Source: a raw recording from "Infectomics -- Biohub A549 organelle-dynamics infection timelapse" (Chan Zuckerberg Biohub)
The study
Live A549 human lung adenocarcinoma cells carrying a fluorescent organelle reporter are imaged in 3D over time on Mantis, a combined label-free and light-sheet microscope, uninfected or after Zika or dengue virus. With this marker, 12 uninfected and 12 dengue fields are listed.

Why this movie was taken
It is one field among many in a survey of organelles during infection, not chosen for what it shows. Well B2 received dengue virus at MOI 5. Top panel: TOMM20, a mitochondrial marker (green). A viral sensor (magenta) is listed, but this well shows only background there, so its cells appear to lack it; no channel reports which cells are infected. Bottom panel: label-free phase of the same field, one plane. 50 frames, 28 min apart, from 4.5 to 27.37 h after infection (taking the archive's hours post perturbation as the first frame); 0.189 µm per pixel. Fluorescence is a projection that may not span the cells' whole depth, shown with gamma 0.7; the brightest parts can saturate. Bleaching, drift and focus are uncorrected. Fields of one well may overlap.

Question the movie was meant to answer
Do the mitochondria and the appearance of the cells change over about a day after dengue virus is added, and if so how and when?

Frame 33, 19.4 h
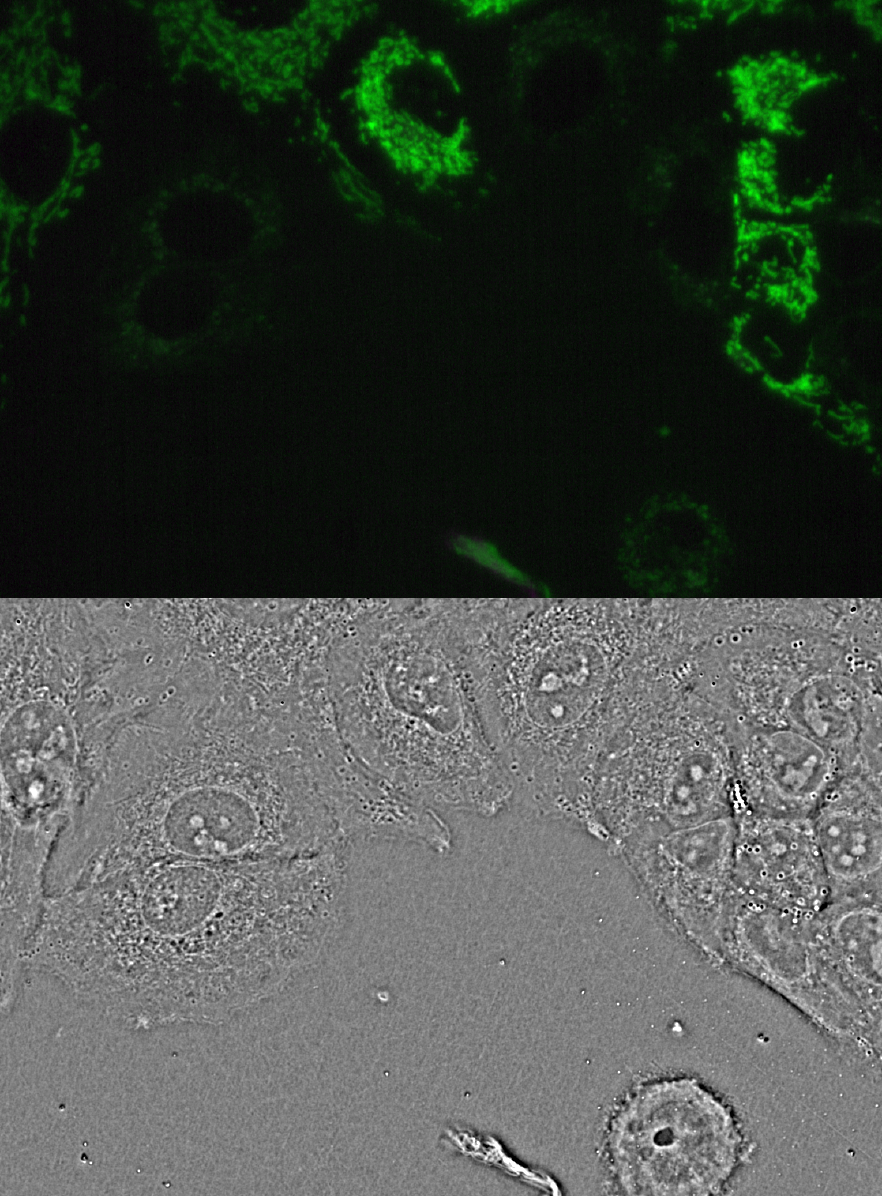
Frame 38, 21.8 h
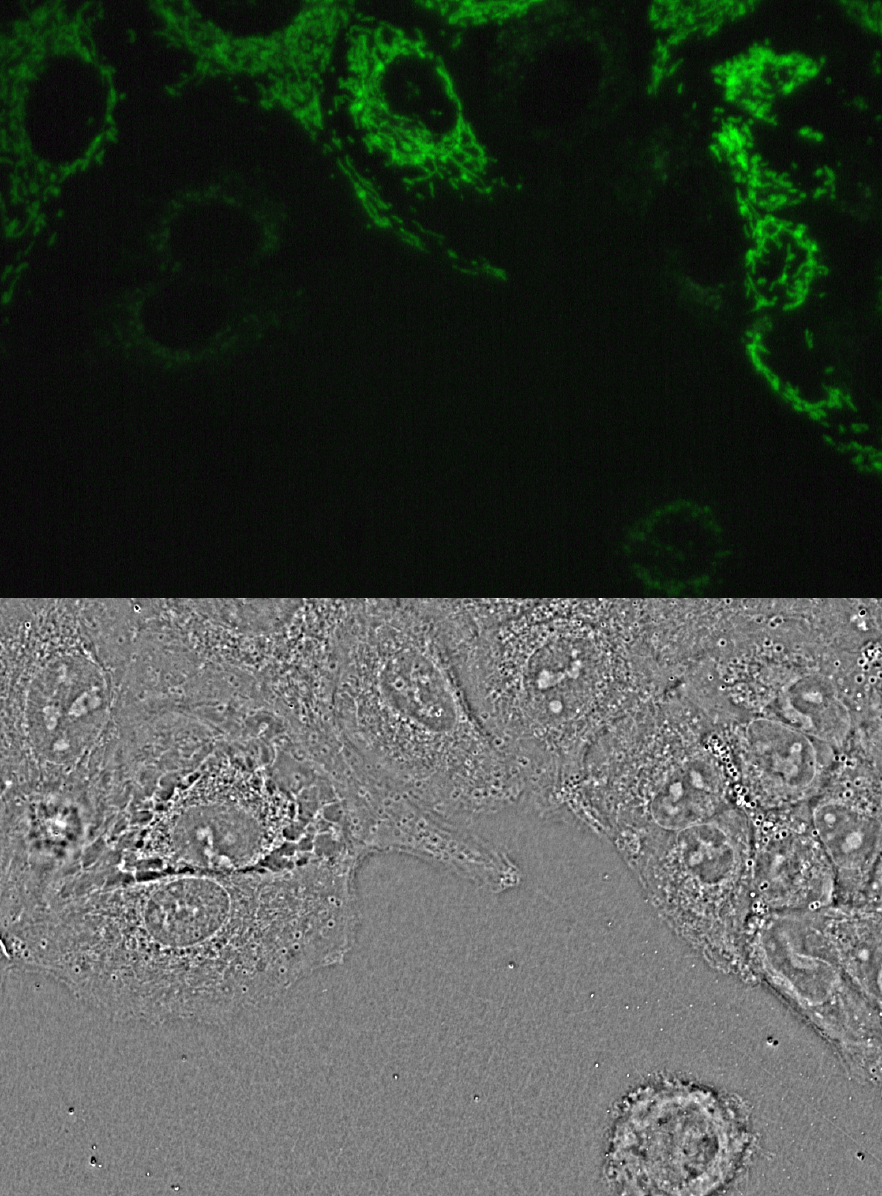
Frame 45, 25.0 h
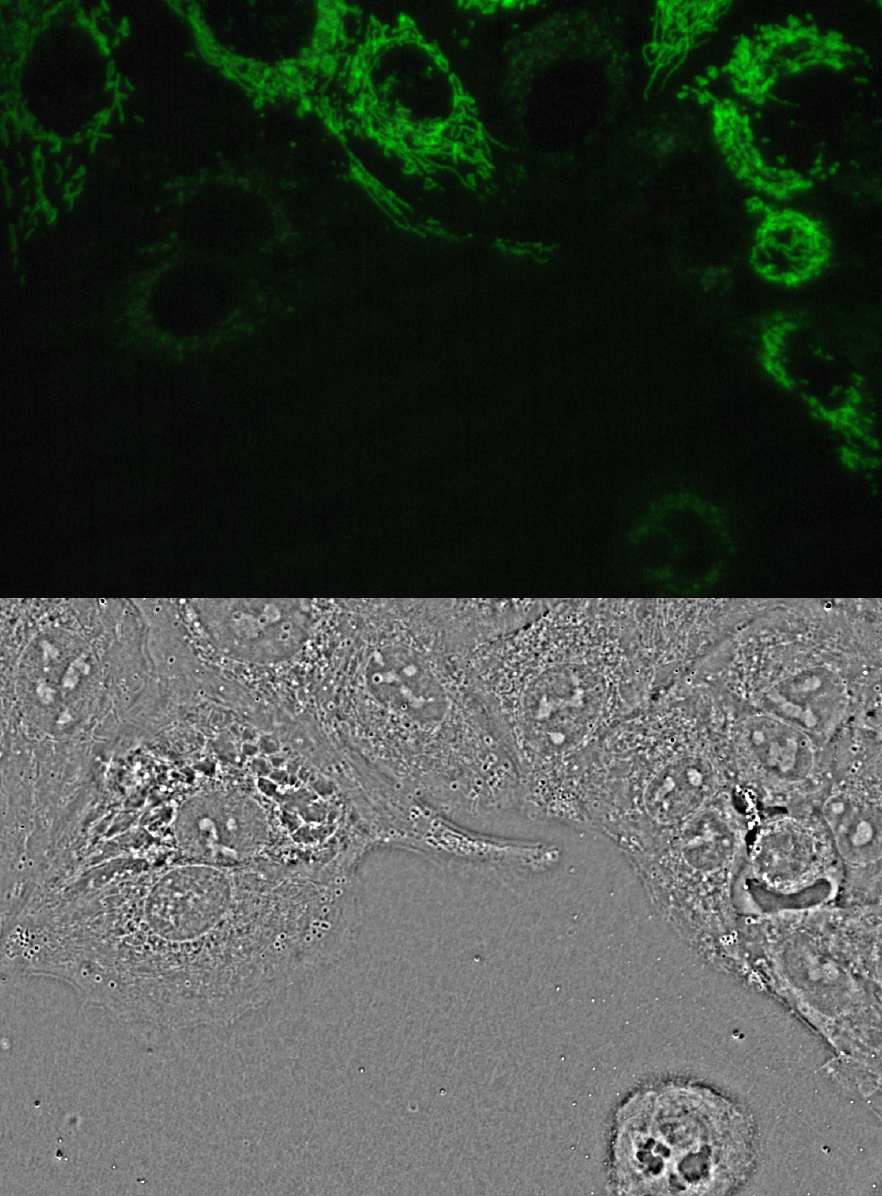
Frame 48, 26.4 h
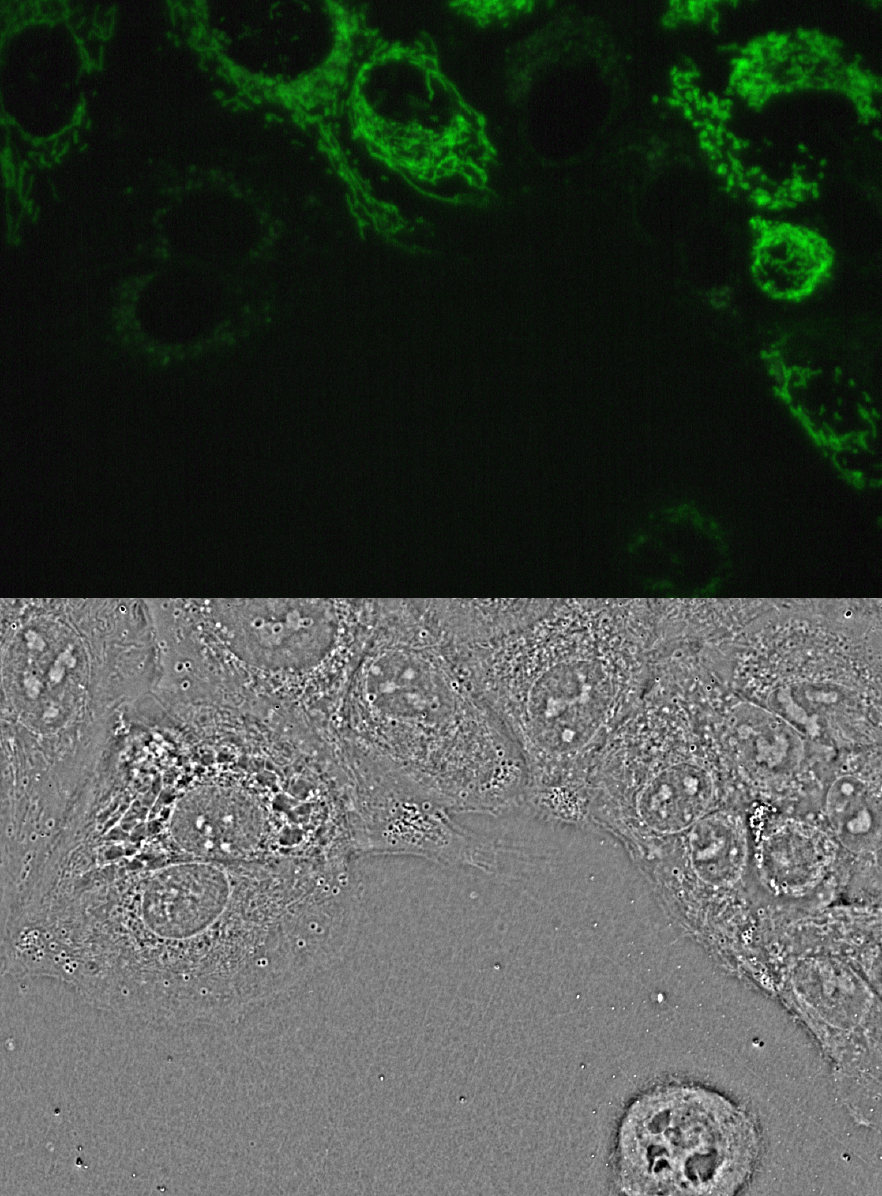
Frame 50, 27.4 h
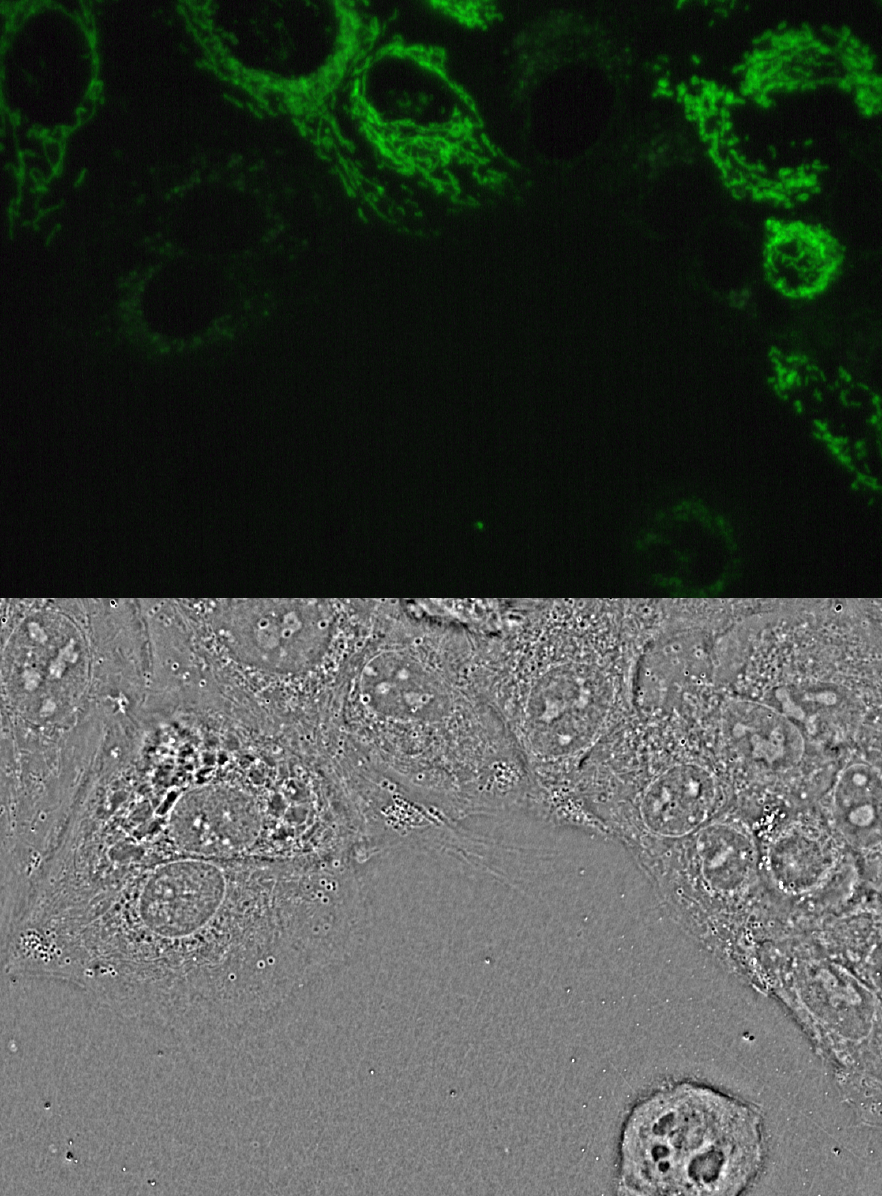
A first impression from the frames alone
Abrupt perinuclear vacuolation of one cell that stays spread and keeps its nucleus and nucleoli for about 7 h. Seen: dark spaces appear along the lower boundary by 20.4 h and form a strand-crossed web round the nucleus by 20.8 to 21.3 h. They persist and coarsen above the nucleus by 27.4 h, without rounding or nuclear loss, while the neighbour below stays free of them. Known: fluid-filled cytoplasmic vacuoles with a preserved nucleus can come from swollen ER (paraptosis-like), macropinosomes or blocked endosome maturation, and flaviviruses remodel ER. Inference: an onset within one or two frames suits a threshold event such as osmotic swelling or a macropinocytic burst better than slow accumulation. Viral cause is open because no channel reports infection.

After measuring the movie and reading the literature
One spread cell suddenly fills with dark spaces
In one cell, in one of six movies examined, a web of dark spaces appeared around the nucleus within about an hour and a half and lasted nearly seven hours while the cell stayed flat and attached; whether the spaces lie inside the cell, and whether the added dengue virus had any part in it, was not tested.

What could not be tested comes first. There is no z-stack, organelle marker for these spaces, infection readout or blind prevalence count. The claim kept is therefore narrow: one cell, in one of six movies.

This cell lies flat between two neighbours. A thin dark seam is present on its lower border by 18.5-19.4 h. Between 20.4 and 21.3 h dark, thin-walled polygonal spaces appear on all sides of its nucleus. Strongly dark area in a fixed window, 1.1-3.0% over the preceding frames, reaches 9.7% at 21.3 h and about 15% later. The lower neighbour stays at 1.3-4.7% and background texture shows no matching change. Spaces over 2 um2 total 10-43 um2 at the sampled times just before, 106 um2 at 21.3 h and about 150-175 um2 late; the last figures include some debris. The phase panel is one plane rather than a projection or average, so averaging did not create the web; its high-pass contrast would, however, make any small gap look dark.

The nucleus and nucleoli persist. By eye a joined nucleolus becomes compact spots between 25.5 and 26.0 h, but the same segmentation found equally small, separate blobs before onset and one neighbour changes similarly. I do not count this as a finding.

What the spaces are is unsettled. Polygons around the whole nucleus favour fluid-like vacuoles inside the cell. The border seam, and an equally dark gap around a rounding cell elsewhere, favour gaps between or beneath cells. TOMM20 is slightly lower in the spaces in 8 of 8 frames, but the difference is small, and at one frame the remaining area was brighter than the strands. I put intracellular vacuoles at about 65%. Dead-cell debris sits beside the cell at onset and overlaps it later; a role as trigger is possible.

Dengue as the cause is untested. No full case appeared in two other dengue movies or three uninfected ones. One of the two dengue movies had a brief partial relative, and none of the three controls did at four sampled times, which could miss so short an event. My automatic detector did not separate this cell from controls. About three deaths looked at in dengue fields blebbed with no preceding web.

Zika-induced vacuolation with paraptosis-like death is already reported, as the review I opened describes (also), as are vacuolated monocytes after dengue exposure. No paper accompanies the record. What is left as new is one well-timed single-cell course in a dengue-treated A549 well: a real event of a known kind, cause unknown.

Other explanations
1) Fluid gaps under or between cells, or partial retraction leaving cytoplasmic strands (about 30-35%). For: border seam from f31-33; a crescent gap round a rounding cell at about 24-25 h looks equally dark; long parallel strands on the left at f39-44. Against: polygons on all sides, outer lamella visible at f37. Not excluded without the z-stack. 2) Focus, display or projection (under 5% for the web): the phase panel is one plane, not a projection or average, and neighbour and background in the same frames change little. A plane passing through a different height of this cell alone cannot be wholly excluded, but neighbours stay in focus. High-pass phase contrast does make any small low-density gap look dark, so it affects what the spaces ARE more than whether they appeared. 3) Dead-cell debris as trigger (about 15%). For: debris lies by the left edge at onset and overlaps the web by f43-50. Against: near these cells from f24 without effect; right-hand spaces and the border seam arise away from it. 4) Macropinocytic burst, ER swelling or blocked endosomes: not separable. 5) Sporadic stress or phototoxicity independent of virus: at least as likely as dengue; three fields of one control well cannot exclude a rare event.

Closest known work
Nearest opened: PMC6971992, review reporting that time-lapse and electron microscopy showed extensive ER-derived vacuoles in Zika-infected cells, then paraptosis-like death. Same: cytoplasmic vacuoles followed over time. Differs: Zika, ER origin shown, death seen. Left as new here: only a single-cell time course, in A549 in a dengue-treated well, with infection unknown. Its primary source PMC5470047 (Monel 2017) was tried and is not in the open collection. PMC7508361 (opened): Zika in human myoblasts, vacuolization at 48 h without caspase activation. PMC9555206 (opened): Zika vacuoles in neural progenitors, more at 72 h. PMC8121593 (opened): dengue exposure raises vacuolated monocytes to 82.5% vs 24.1% mock at 24 h; blood cells, fixed stain. PMC11581322 (abstract only): transient vacuolization after massive BK polyomavirus entry. PMC4329815 (abstract only): enlarged vacuoles from perturbed macropinocytosis.

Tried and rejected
Automatic dark-hole density detector over six movies: it failed its positive control as a prevalence measure (maximum 25 for this cell; 26-27 in the other dengue movies; 18, 21 and 23 in the three controls, from droplets and borders). Automatic debris tracking: usable to about frame 34, then locks onto the web; later positions by eye. Nucleolar compaction as a sign of dying: withdrawn as a finding, because pre-onset blobs were as small and numerous. Vacuolation before death: about 3 deaths in other dengue fields showed none. Focus artefact: rejected with the neighbour control. Fields B2 000000, C4 002000 and B1 001000 not opened (limit of 5).

